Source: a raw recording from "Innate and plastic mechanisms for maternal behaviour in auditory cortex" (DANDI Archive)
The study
The authors image calcium in excitatory or inhibitory neurons of the auditory cortex of female mice while playing tones, recorded pup calls and calls altered in tempo, and ask how much of the cortex's sensitivity to pup distress calls is innate and how experience with pups and oxytocin shape it.

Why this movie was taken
It is one of many recordings following virgin females co-housed with a mother and litter, tested for pup retrieval every 12 h and imaged at set stages. This C57BL/6 female had just begun to retrieve pups. Frequency sweeps were played; the session name suggests 64 to 12 kHz at 150 ms intervals, but sound times are not stored. Two-photon imaging in vivo of a calcium indicator (type not recorded) in excitatory neurons; a cell brightens as calcium rises with firing. One grey panel, 3.9 frames per second, 0 to 59.14 s, an excerpt (raw frames 62-295 of 420). Running mean of 3 frames (0.8 s) and slight smoothing blur fast events; fixed contrast; no motion or bleaching correction, so shifts of the whole field may be movement. Scale not recorded; orientation may be rotated or mirrored. The clip was not chosen for its content and may be uneventful.

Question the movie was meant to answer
Which excitatory neurons, if any, change brightness while sweeps are played, when, and for how long?

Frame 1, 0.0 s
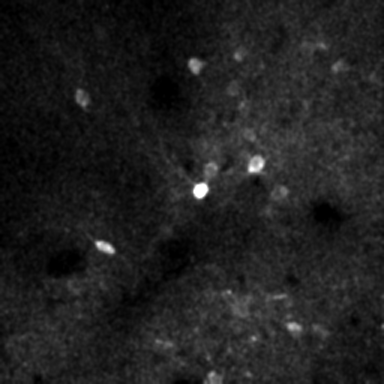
This is a living patch of auditory cortex in which excitatory neurons carry a calcium indicator. When such a neuron fires, calcium enters through voltage-gated channels, binds the indicator and brightens the cell, then is pumped out over roughly a second, depending on the sensor. These neurons receive sound-driven input through the thalamus and local circuits, with inhibition shaping when and to what they fire. The sweeps ask which cells respond in a female that has just begun retrieving pups; altered responses could reflect plasticity from co-housing and oxytocin, but one session cannot show that.

At the start, only about a dozen or so somata stand out from a dim neuropil of fine dendrites and axons. Several, including the bright cell right of centre, are rings, as expected when indicator fills the cytoplasm but is kept out of the nucleus. The brightest soma is solid, saturated and trails a thin process; it may be firing, or hold a lot of indicator, some perhaps in its nucleus. The spindle-shaped bright cell is equally ambiguous. Dark, unlabelled gaps and a diagonal band are probably blood vessels, either in the plane or shadowing it from above. One frame gives baseline brightness, so activity must be judged by change.

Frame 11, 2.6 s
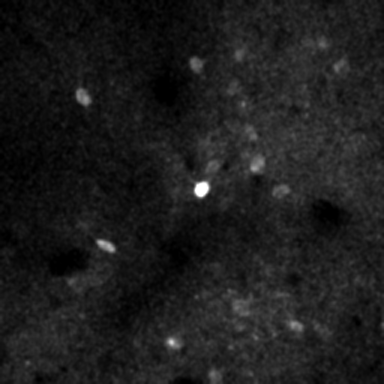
The neuron right of centre is probably clearing calcium after firing just before the clip began, while a lower-field soma now fires. The ring-shaped neuron right of centre loses about three-quarters of its excess brightness by 2.6 s, fast at first and then more slowly, as expected when calcium is pumped out after a burst. Its close neighbour stays nearly constant, so a general loss of focus is unlikely. The thin process of the saturated soma and a short lower-field neurite fade too, perhaps also by clearance.

In the lower field, a faint elongated structure fades while a compact soma beside it doubles in brightness within about half a second, near 1.9 s, peaks at about 2.3 s and begins to decline. An abrupt rise with a slower fall suits a burst of spikes better than a cell body drifting into focus. The upper-left soma brightens briefly near 0.5 s, and the lower-edge and elongated lower-right somata start dimming after 2 s. The field slips sideways only slightly. The saturated soma cannot report any change, and a broad population response is not evident.

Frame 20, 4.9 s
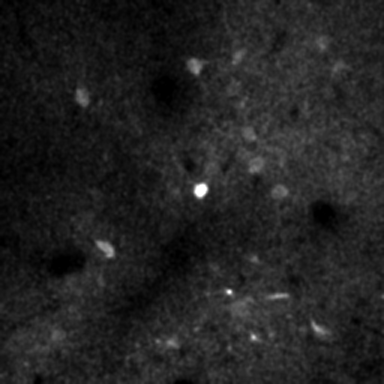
A set of lower-field dendrites takes up calcium together, probably in one active neuron or under shared input. Two bright puncta and a short straight neurite begin to brighten at about 3.1-3.3 s, peak together near 4.1 s and then fall over the next second or so, while a fine straight process extends from one punctum. The puncta are probably dendrites cut across, and the neurite a dendrite lying in the plane. No soma brightens with them in this patch, so their parent cell probably lies above or below. The nearby ring-shaped soma loses its outline at the same time, so some movement in depth remains possible.

Elsewhere, the upper-left soma rises briefly near 3 s and the spindle-shaped cell near 3.8 s before both dim, as small calcium transients would. The compact lower-field soma fades slowly after its burst, while the elongated lower-right cell loses its remaining signal quickly.

From about 4.5 s a broader change starts: a small structure appears below centre, a curved process beside the fading lower-right cell, a second structure beside the spindle-shaped cell, and the neuropil begins to brighten.

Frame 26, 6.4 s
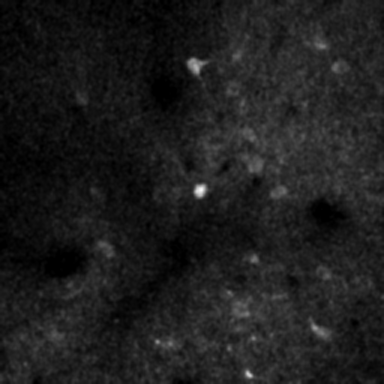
A wave of activity sweeps through the neuropil of the whole field, peaking near 5.1-5.4 s and half over within about a second. Many dendrites and axons brighten at once, by about 15% in the upper right, as expected if they shared a volley of input; the interiors of the dark vessels do not brighten, so a change in light level cannot explain it. A few cells join in: the upper soma peaks near 5.9 s and shows two tapering processes, probably dendrites; the small structure below centre, the elongated lower-right cell and a small lower-field structure peak near 5.1-5.4 s; and a faint ring-shaped soma appears in the lower right. A punctum at the lower edge follows from about 6.1 s.

The upper-left soma almost vanishes, the spindle-shaped cell dims and the central soma falls below saturation near 5.9 s, probably by clearing calcium from earlier firing. Rings far from these cells lose contrast at the wave's peak and sharpen as it passes, which brighter surrounding neuropil can explain, though a small shift in depth may add to it. A sweep could have driven this wave, but its sound time is unknown.

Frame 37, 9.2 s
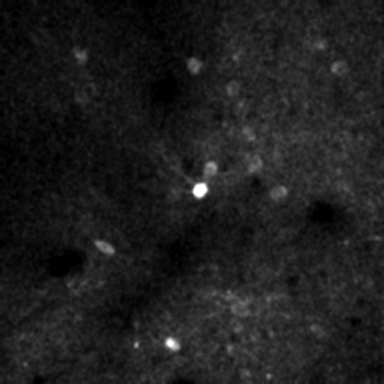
Several neurons fire nearly together at about 8.4-8.7 s, after the earlier neuropil wave has died away. The central soma dims until 8.2 s, then doubles and saturates again by 8.7 s with fine processes, probably dendrites, beside it. A compact lower-field soma and a nearby punctum rise within the same half second, as does the ring-shaped soma touching the central one. A small soma at the far upper left brightens slightly later, and the spindle-shaped cell by 9.2 s. The close neighbour of the neuron right of centre does not change, and the upper soma simply continues to fade and lose its dendrites, so synchronous calcium entry is likelier than a jump of the imaging plane. Shared input could recruit these scattered cells.

Between the wave and this burst, the field falls below its earlier level and the dark gaps look wider, most clearly near 6.5-7.5 s. Vessel dilation after neural activity would produce this: in other mouse cortex, brief stimulation dilates arterioles within 5 s [PMC9780254]. Movement could also contribute, and neither event can be assigned to a sweep.

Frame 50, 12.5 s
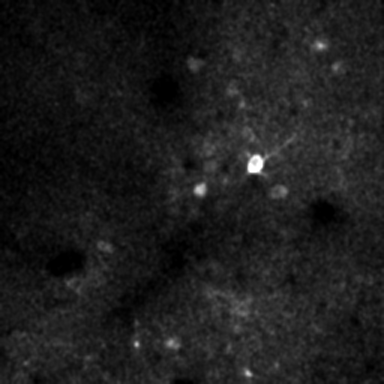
One excitatory neuron right of centre now fires strongly, the clearest calcium transient so far. Its dim soma gains a clearer ring by 12.0 s and nears or reaches saturation by 12.5 s, when processes, probably dendrites, light up from the cell body. Its less bright centre fits an indicator mostly excluded from the nucleus. The soma just beside it hardly changes, so a focus shift alone is unlikely. A burst of spikes, with calcium also entering the dendrites, is the likelier cause; averaging blurs the true onset.

Smaller transients come earlier and elsewhere. A far upper-right cell brightens by 10.2 s, peaks near 10.8 s and then fades; a faint soma above the ring that touches the central cell appears from about 10.4 s; and a lower-edge structure flashes at 12.2-12.5 s. The central and lower-field somata dim gradually in place as their calcium clears, and the spindle-shaped cell peaks near 10 s before following the same course. Activity looks sparse and staggered; without sound times, none can be tied to a sweep.

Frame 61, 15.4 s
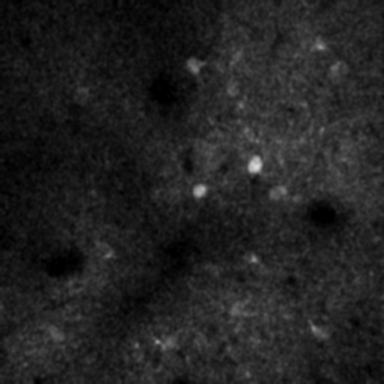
The strongly active neuron right of centre is recovering from its burst, clearing calcium from its dendrites before its soma, as a broad neuropil wave now begins. The dendrites shorten and nearly vanish by 13.6 s, while the soma stays saturated until about 13.8 s and then dims through 15.4 s, still above its pre-burst level. Thin dendrites probably clear faster because they have more membrane per volume, though their weaker signal also drops out of view sooner. The paler centre fills in by 13.1 s, perhaps from delayed nuclear calcium. The central soma has its own smaller transient, rising by about 40% from 14.2 s and peaking near 14.6 s, while the burster's close neighbour holds steady.

From about 14.8 s the neuropil brightens across the field, peaking near 15.4 s, about 10.3 s after the first such wave. The same cells take part: the upper soma regains a process, the elongated lower-right cell returns, and the small structures below centre and in the lower field light up. Recurrence in the same set suggests repeated shared drive, possibly a sweep, though a repeated depth shift is also conceivable.

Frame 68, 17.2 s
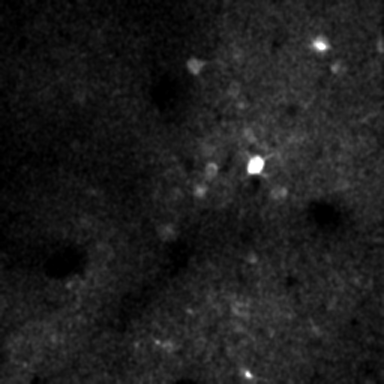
Several scattered excitatory neurons now fire within about a second, including a second burst in the neuron right of centre. That neuron keeps clearing calcium until about 16.6 s, then brightens sharply by 16.9 s, saturates by 17.2 s and lights its dendrites again, some 4-5 s after its first burst. Its close neighbour and the upper soma barely change, which argues for renewed spiking over a focus shift.

A compact cell in the far upper right brightens from 16.6 s and saturates. A small structure at the lower edge rises earlier, by 16.4 s, and is already weakening; it could be a dendrite or part of a soma. A ring-shaped soma left of the bursting cell and a fainter soma below it emerge last, probably from calcium entry into cytoplasm. These staggered onsets suggest loosely shared drive or coincidence, though averaging blurs their order.

The central soma keeps dimming, while the elongated lower-right cell and surrounding neuropil fade, from quieter inputs or slight defocus. Whether a sweep triggered this cluster remains unknown.

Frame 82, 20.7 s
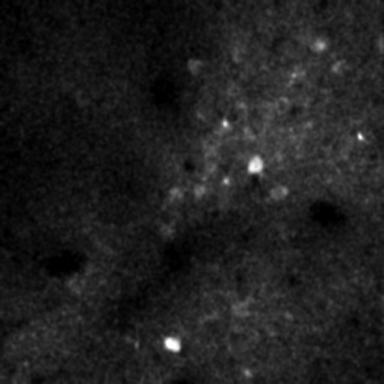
The cluster of active neurons is now clearing calcium, while new neurons and a patch of neuropil become active. The neuron right of centre loses its dendrites by 18.4 s, but its soma stays saturated until about 20 s and only then dims. That plateau, about 3 s against roughly 1.3 s after its first burst, suggests more or prolonged spiking, though saturation hides the detail. The far upper-right cell fades steadily; left of the bursting neuron, the ring-shaped soma peaks near 17.7 s and the central soma just below it has a small transient near 18.4 s, so their firing is staggered.

In the lower field, a compact soma, active before, rises abruptly at about 20.2 s and saturates by 20.7 s, probably a fresh burst. A soma to the left of the central one rises more weakly at the same moment. Within the last half second, the upper-right neuropil brightens and new puncta appear, perhaps from shared input to many fine dendrites and axons. The bursting cell's close neighbour holds steady, arguing against a large focus shift, but a small one could still reveal puncta. Any link to a sweep remains unknown.

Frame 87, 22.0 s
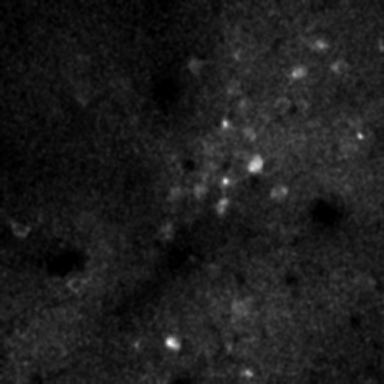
A brief wave of activity passes through the neuropil and a few neurons in the upper right, then subsides. Neuropil brightness peaks near 21.0-21.2 s and is falling by 22.0 s, as if many dendrites and axons shared a short volley of input. With it, one upper-right neuron brightens from a faint patch into a soma with short dendrites, peaks near 21.2-21.5 s, then loses the dendrites as the soma dims more slowly. A ring-shaped soma below it follows a similar but weaker course, while a small soma below and left of the bursting neuron appears at 21.0 s and is clearest near 21.5 s.

This strengthens the shared-input reading, since the bursting neuron's close neighbour stays steady. The lower-field soma drops below saturation as calcium probably clears. Near the left edge, a cup-shaped cell emerges from 21.5 s and a ring below it sharpens; late firing or a small depth shift could explain both. A sweep could have driven the volley, but so could spontaneous activity.

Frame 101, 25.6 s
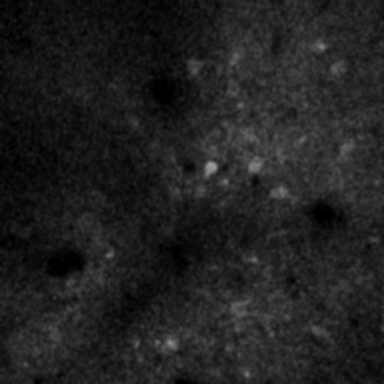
A new burst appears in one excitatory neuron while the previously active cells clear calcium, and a third broad neuropil wave begins at the end. Just left of the neuron that burst earlier, a soma barely visible at 23.8 s stands out as a ring by 24.3 s, is brightest near 24.8 s with a paler core and a short stub, probably a proximal dendrite, then dims by 25.6 s. That sequence fits calcium rising in nucleus-sparing cytoplasm. It is probably the ring-shaped cell active near 17.7 s, in the same place. The close neighbour of the earlier burster holds steady, so a focus shift alone is unlikely.

The earlier burster dims gradually, without rebounding, and the upper-right neuron active in the volley fades into neuropil by about 23.8 s. The lower-field soma and the cup-shaped cell near the left edge also fade.

From about 25.1 s the neuropil brightens across the field, and the upper soma, elongated lower-right cell, small structure below centre and small lower-field structure return with it. The same set lit about 10.3 and 20.6 s earlier. So regular a recurrence suggests repeated drive, perhaps by sweeps, rather than chance drift.

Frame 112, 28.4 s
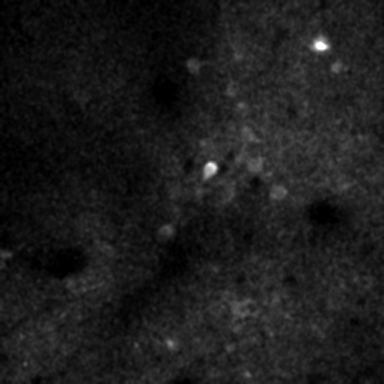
Two excitatory neurons now fire strongly, close together in time but not in step, after the third neuropil wave peaks near 25.9 s and subsides. The compact far upper-right cell, active near 10.8 and 17 s, brightens from 27.1 s, saturates by 27.4 s and is still saturated at 28.4 s, so spiking or slow calcium clearance is holding its signal up. The neuron left of the earlier burster first clears to a low near 26.6 s, then climbs from 27.1 s to near saturation at 27.9 s, its stub, probably a proximal dendrite, filling too. This second burst, about 3 s after its first, suggests repeated drive. The earlier burster and its neighbour barely change, which argues against a shared focus effect.

Weaker rises accompany them: a cell at the left edge beside a vessel brightens from about 27 s, and a faint ring beside the dark band, which also lit near 17.7 s, from 27.5 s. With the wave over, the upper soma rounds up and the elongated lower-right cell and scattered puncta fade. The dark gaps widen slightly, as dilating vessels would. A shared sweep cannot be confirmed.

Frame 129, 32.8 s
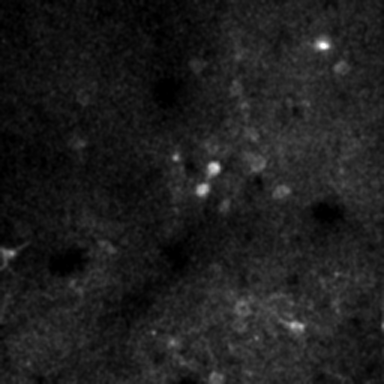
A small cluster of neighbouring excitatory neurons now fires in a staggered sequence. The central soma, bright at the start and barely visible at 28.4 s, brightens by 29.2 s, peaks near 29.5 s and stays well above its starting level, so calcium clears slowly or spiking continues. The neuron above it dims until about 30.2 s, then nears or reaches saturation at 31.2-32.0 s, its third burst in about 7 s. A third soma below them peaks around 30.7-31.2 s and fades by 32.8 s, and a small structure to their upper left flashes from 31.6 s, peaking near 32.2 s. The earlier burster's neighbour stays steady, favouring firing over refocus. Shared local input could explain the clustering, but no sweep can be matched to it. The far upper-right cell clears slowly until about 31.5 s.

From about 32.3 s the left-edge cell and then the elongated lower-right cell brighten, each with processes that are probably dendrites filling with calcium. The tissue slips slightly sideways at the same time, so movement may contribute to what enters the plane.

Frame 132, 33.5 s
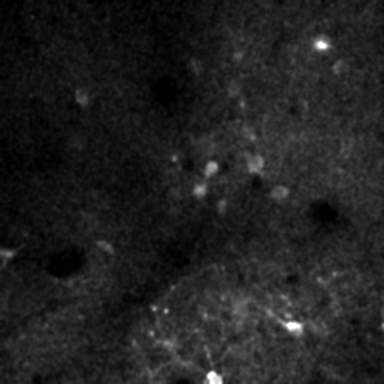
A local volley of activity erupts in the lower field, lighting two somata, their dendrites and the neuropil around them. The soma at the lower edge climbs from a dim disc at 32.8 s to saturation by 33.3-33.5 s, with a straight process, probably a dendrite, rising from it. The elongated lower-right cell saturates too, a tapering dendrite filling from its soma, and puncta and neuropil brighten between them. Their rise within about half a second, confined to the lower field, suits shared input and spiking better than a change of depth, which should alter the whole field. The ring-shaped neuron between them loses its outline, as brighter neuropil around and across it could explain.

Elsewhere the changes are scattered: the far upper-right cell rises again while still bright, one upper-left soma brightens faintly as the one below it fades, and the two clustered neurons left of the earlier burster keep clearing calcium. The field is still displaced slightly sideways, so some movement is real and may add to the picture. This volley breaks the regular spacing of the earlier field-wide waves, and no sweep can be assigned to it.

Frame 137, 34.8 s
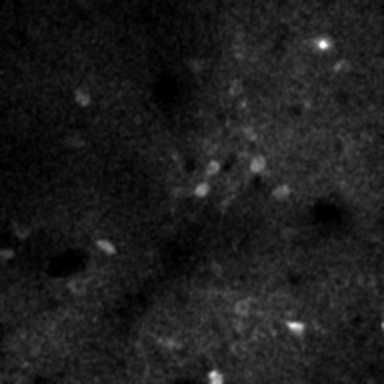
The lower-field volley now dies away as its neurons clear calcium, dendrites first, while weaker transients appear elsewhere. Puncta and bright neuropil hold until 33.8 s, then fade together and are mostly gone by 34.6 s. The elongated lower-right cell loses its process by about 34.6 s but keeps a bright soma, and the lower-edge soma loses its dendrite before its body dims by about a third. Thin dendrites emptying before somata is what calcium clearance should look like. The ring-shaped neuron between them regains its outline as the neuropil around it darkens, so its blurring need not mean a change of depth.

Far away, the earlier burster brightens by about half, peaking near 34.0 s, a small transient without visible dendrites. The spindle-shaped cell doubles by 34.3 s, and the cup-shaped cell flashes near 34.5 s as the left-edge cell below it fades. Its steady neighbour argues against a focus change at the burster, though a small recoil of the tissue may contribute. The far upper-right cell stays bright. None of this can be tied to a sweep.

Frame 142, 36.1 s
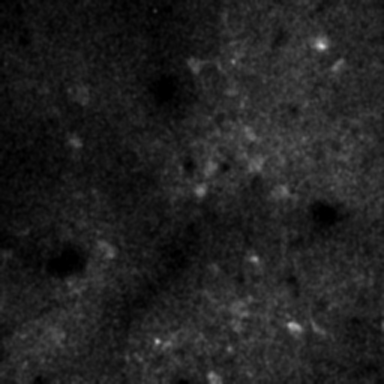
A fourth field-wide neuropil wave builds, peaking at about 36.1 s and keeping to the spacing of about 10.3 s set by the earlier three. As the neuropil brightens, the same small group of cells lights up: the upper soma gains contrast and a curved process, the small structure below centre appears, a thin process emerges beside the bright lower-right cell, and a small lower-field structure brightens sharply. This regular return of one set of cells is what a repeated stimulus would produce, and makes them the best candidates so far for sweep responders. A rhythmic movement of the tissue could also bring them back.

Meanwhile, the earlier burster and the two clustered neurons to its left dim and lose their outlines, because their calcium is clearing and the neuropil around them is brighter. Their steady neighbour also looks less sharp without losing brightness. The lower of the two upper-left somata has its own transient near 35.5 s as the other fades, the spindle-shaped cell dims while a structure beside it brightens, and the far upper-right and lower-edge cells keep clearing.

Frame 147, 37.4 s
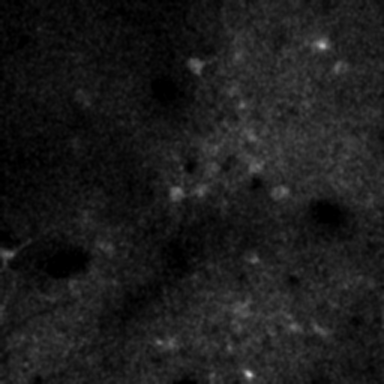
The neuropil wave subsides, and a few neurons fire just after it. At the lower edge, a compact structure rises by 36.5 s and is bright by 36.6-37.1 s, as it also was after the first two waves. The soma just left of the clustered neurons emerges at 36.9 s and strengthens through 37.4 s while its nearest neighbour changes little, probably a burst. The left-edge cell brightens in the same second and shows thin processes skirting the dark gap. These are separate cells rising abruptly, so firing is likelier than a common change of depth.

As the neuropil darkens, the neighbour of the earlier burster and a far upper-right cell stand out as rings again, and the upper soma and small structure below centre fade. The dark gap beside the left-edge cell widens, about 1-2 s after the wave's peak. That delay suits a vessel dilating in response to neural activity, although slow spontaneous vessel motion near 0.1 Hz is also known in mouse brain [PMC11023696]. The central and bright lower-right somata dim steadily by calcium clearance. No sound time is available to confirm a sweep.

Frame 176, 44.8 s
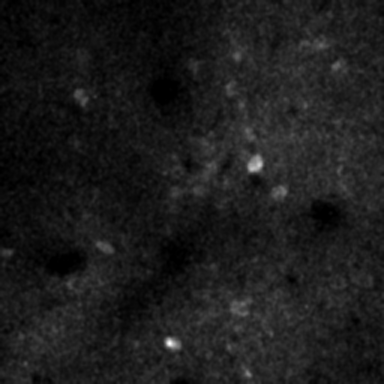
The neuron right of centre fires a third strong burst, about 22 s after its second, then slowly clears calcium. It was a faint patch at 37.4 s; by 38.7 s its soma is a bright ring with a paler core and a long thin process, probably a dendrite. By 39.9 s the process has mostly faded while the soma is uniformly saturated, so calcium probably reached the nucleus late, though saturation can hide a ring. The soma dims from about 40.5 s and, after a small rebound near 44 s, is still well above its starting level at 44.8 s. Its close neighbour holds steady, arguing against refocus. A small upper-right soma fires almost in step with the burst, peaking near 39.2 s.

The soma left of the clustered neurons fades by about 41 s, consistent with calcium clearance. Brief weak transients follow, including a far upper-left soma near 42.5 s. The compact lower-field soma, faint at 43.5 s, jumps to near saturation at 44.0-44.3 s, probably a new burst, with the lower of two left-hand somata near 44.5 s and the spindle-shaped cell rising last. None can be tied to a sweep.

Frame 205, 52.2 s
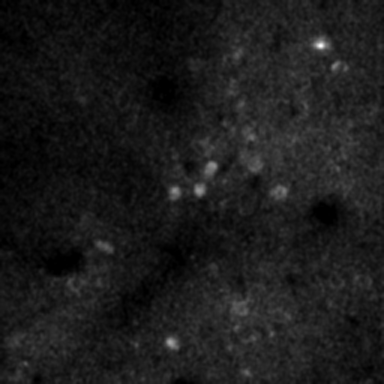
A fifth field-wide neuropil wave peaks near 46.5 s, and strong bursts in scattered neurons follow it. The wave again comes about 10.3 s after the last. The upper soma and small lower-field structure return with it, the structure below centre only weakly, and the lower-edge structure flashes just after. Such regularity, through the same cells, still suggests a repeated stimulus. The dark gaps widen over the next two seconds, as dilating vessels would.

The far upper-right neuron rises by 47.6 s, saturates near 48.4 s and clears slowly. Three neighbours left of the earlier burster then fire in a staggered cluster: the central soma, faint at 48.6 s, rises at about 49.4 s, the leftmost and upper somata at 50.4-50.7 s, and all three dim by 52.2 s as calcium clears. The earlier burster's close neighbour stays steady, arguing against refocus. Overlapping cells were active in sequence around 29-32 s, so shared local or thalamic input is plausible.

The lower-field soma and the spindle-shaped cell rise together at about 48.6-49.4 s, probably co-activity. The earlier burster loses most of its signal by 48.6 s without firing again.

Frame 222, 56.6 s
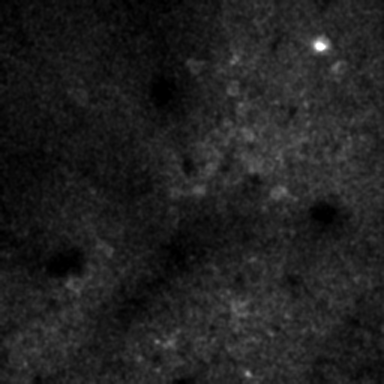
The far upper-right neuron fires again while the trio left of the earlier burster clears calcium, and a sixth neuropil wave is rising. The far upper-right soma dims until about 54.3 s, rebounds sharply to saturation by 55.0 s, peaks near 55.6 s and has shrunk slightly by 56.6 s. This reversal, about 7 s after its previous peak, suggests new spiking on top of incomplete clearance. Other somata do not rise with it, which argues against a field-wide cause. The trio fades gradually over some 4 s, the leftmost becoming faint first, without a new burst.

From about 55.8 s the neuropil brightens across the field, again about 10.3 s after the previous wave. The upper soma and the small lower-field structure return, more weakly than early in the clip, and the spindle-shaped cell weakens. The earlier burster and its neighbour lose their outlines against the brighter neuropil. The lower-field soma, fading since 52.2 s, has cleared as the separate small structure beside it lights up. Six evenly spaced waves in the same tissue suggest repeated external drive, possibly sweeps, although a slow intrinsic rhythm remains possible.

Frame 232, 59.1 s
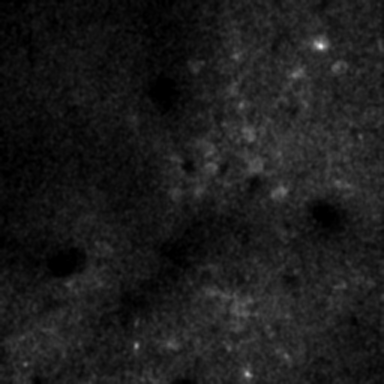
The sixth neuropil wave peaks near 56.8 s and subsides, while a small lower-edge structure has its own transient just after it and the far upper-right neuron keeps clearing calcium. That neuron's bright core shrinks gradually, leaving only a small bright centre by 59.1 s. The lower-edge structure, probably a dendrite or part of a soma, rises within about half a second of 57.0 s, stays bright to about 58.4 s and fades by 59.1 s; it has flashed just after most of the earlier waves too. The dark gaps widen again by about 58 s.

Around 58.0-58.4 s a short process above the right-hand gap lights up and then weakens, with a new punctum in the lower right. From 58.5 s the upper-right soma that was active in the 21 s volley re-emerges, probably by weak firing.

Across the clip, a few neurons burst strongly at irregular times, some neighbours in staggered clusters, while a weaker field-wide wave recurs every 10.3 s or so through a constant small set of cells. The rhythmic set is the likeliest to follow a sound, but without sound times this remains a guess.

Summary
In this patch of auditory cortex, excitatory neurons integrate thalamic and local input. Spikes let calcium in through voltage-gated channels, the indicator brightens, and pumps then clear the calcium. Two kinds of activity overlap. First, a few neurons burst strongly at irregular times. One right of centre fired at about 12.5, 17 and 38.7 s, lighting its dendrites and then clearing over seconds. A far upper-right neuron rose near 10.5, 17, 27.4, 47.6 and 55 s. Neighbours left of the first neuron fired around 24-32 s and again at 49-51 s. Brief volleys passed through upper-right neuropil near 21 s and through the lower field near 33.5 s. Second, a weaker wave crossed the whole neuropil every 10.3 s or so, peaking near 5.1, 15.4, 25.9, 36.1, 46.5 and 56.8 s. The upper soma, a structure below centre, an elongated lower-right cell and a small lower-field structure lit with it, weakening over the clip. Dark vessel profiles widened about 1.5 s after each peak. Sideways movement was slight; depth movement cannot be excluded, but steady neighbours make it an unlikely cause of most changes.

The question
The movie answers it partly. The strongest transients, in the neuron right of centre, the far upper-right neuron and the trio, kept no fixed timing. They fell to half in about 1-5 s, longer when saturated. The best candidates for sweep responses are the cells that brighten with the regular wave. The neuropil rise lasted about 1.5-1.8 s at half height, and the structure below centre halved 1-1.5 s after its peak. The waves came 10.2-10.5 s apart, about 40 imaging frames, and a 420-frame recording would hold about ten such cycles, as a fixed sound schedule might. Sound times are missing, so this is an inference. An earlier pup-call recording from the same mouse lacked this regular rhythm.

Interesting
1. The 10.3 s wave, followed by vessel widening, looks like a repeated neural response with functional hyperaemia. Brief stimulation dilates arterioles within 5 s in awake mouse cortex [PMC9780254], but spontaneous vessel motion near 0.1 Hz is also known [PMC11023696]. I am confident of the rhythm and only moderately confident that sound drives it, since rhythmic tissue movement could bring the same cells back. Sound timestamps, silent or jittered trials, and a calcium-independent marker would test it.

2. The neighbours left of the main burster were active in sequence around 29-32 s and again at 49-51 s, the central soma leading the one above it by over a second both times. Yet they rose together near 8.6 s and in reverse order near 17-18 s, so a fixed order is unlikely. They may share local or thalamic input. Faster imaging over many sweep and silent trials, with shuffled-time controls, would test it.

3. The main burster's paler core filled about 0.6-1.2 s after its ring brightened (by 13.1 and 39.9 s), which could be calcium reaching the nucleus late, potentially relevant to activity-dependent transcription. Confidence is low, because saturation or movement could mimic it. A nuclear-targeted indicator beside a cytoplasmic one would test it.

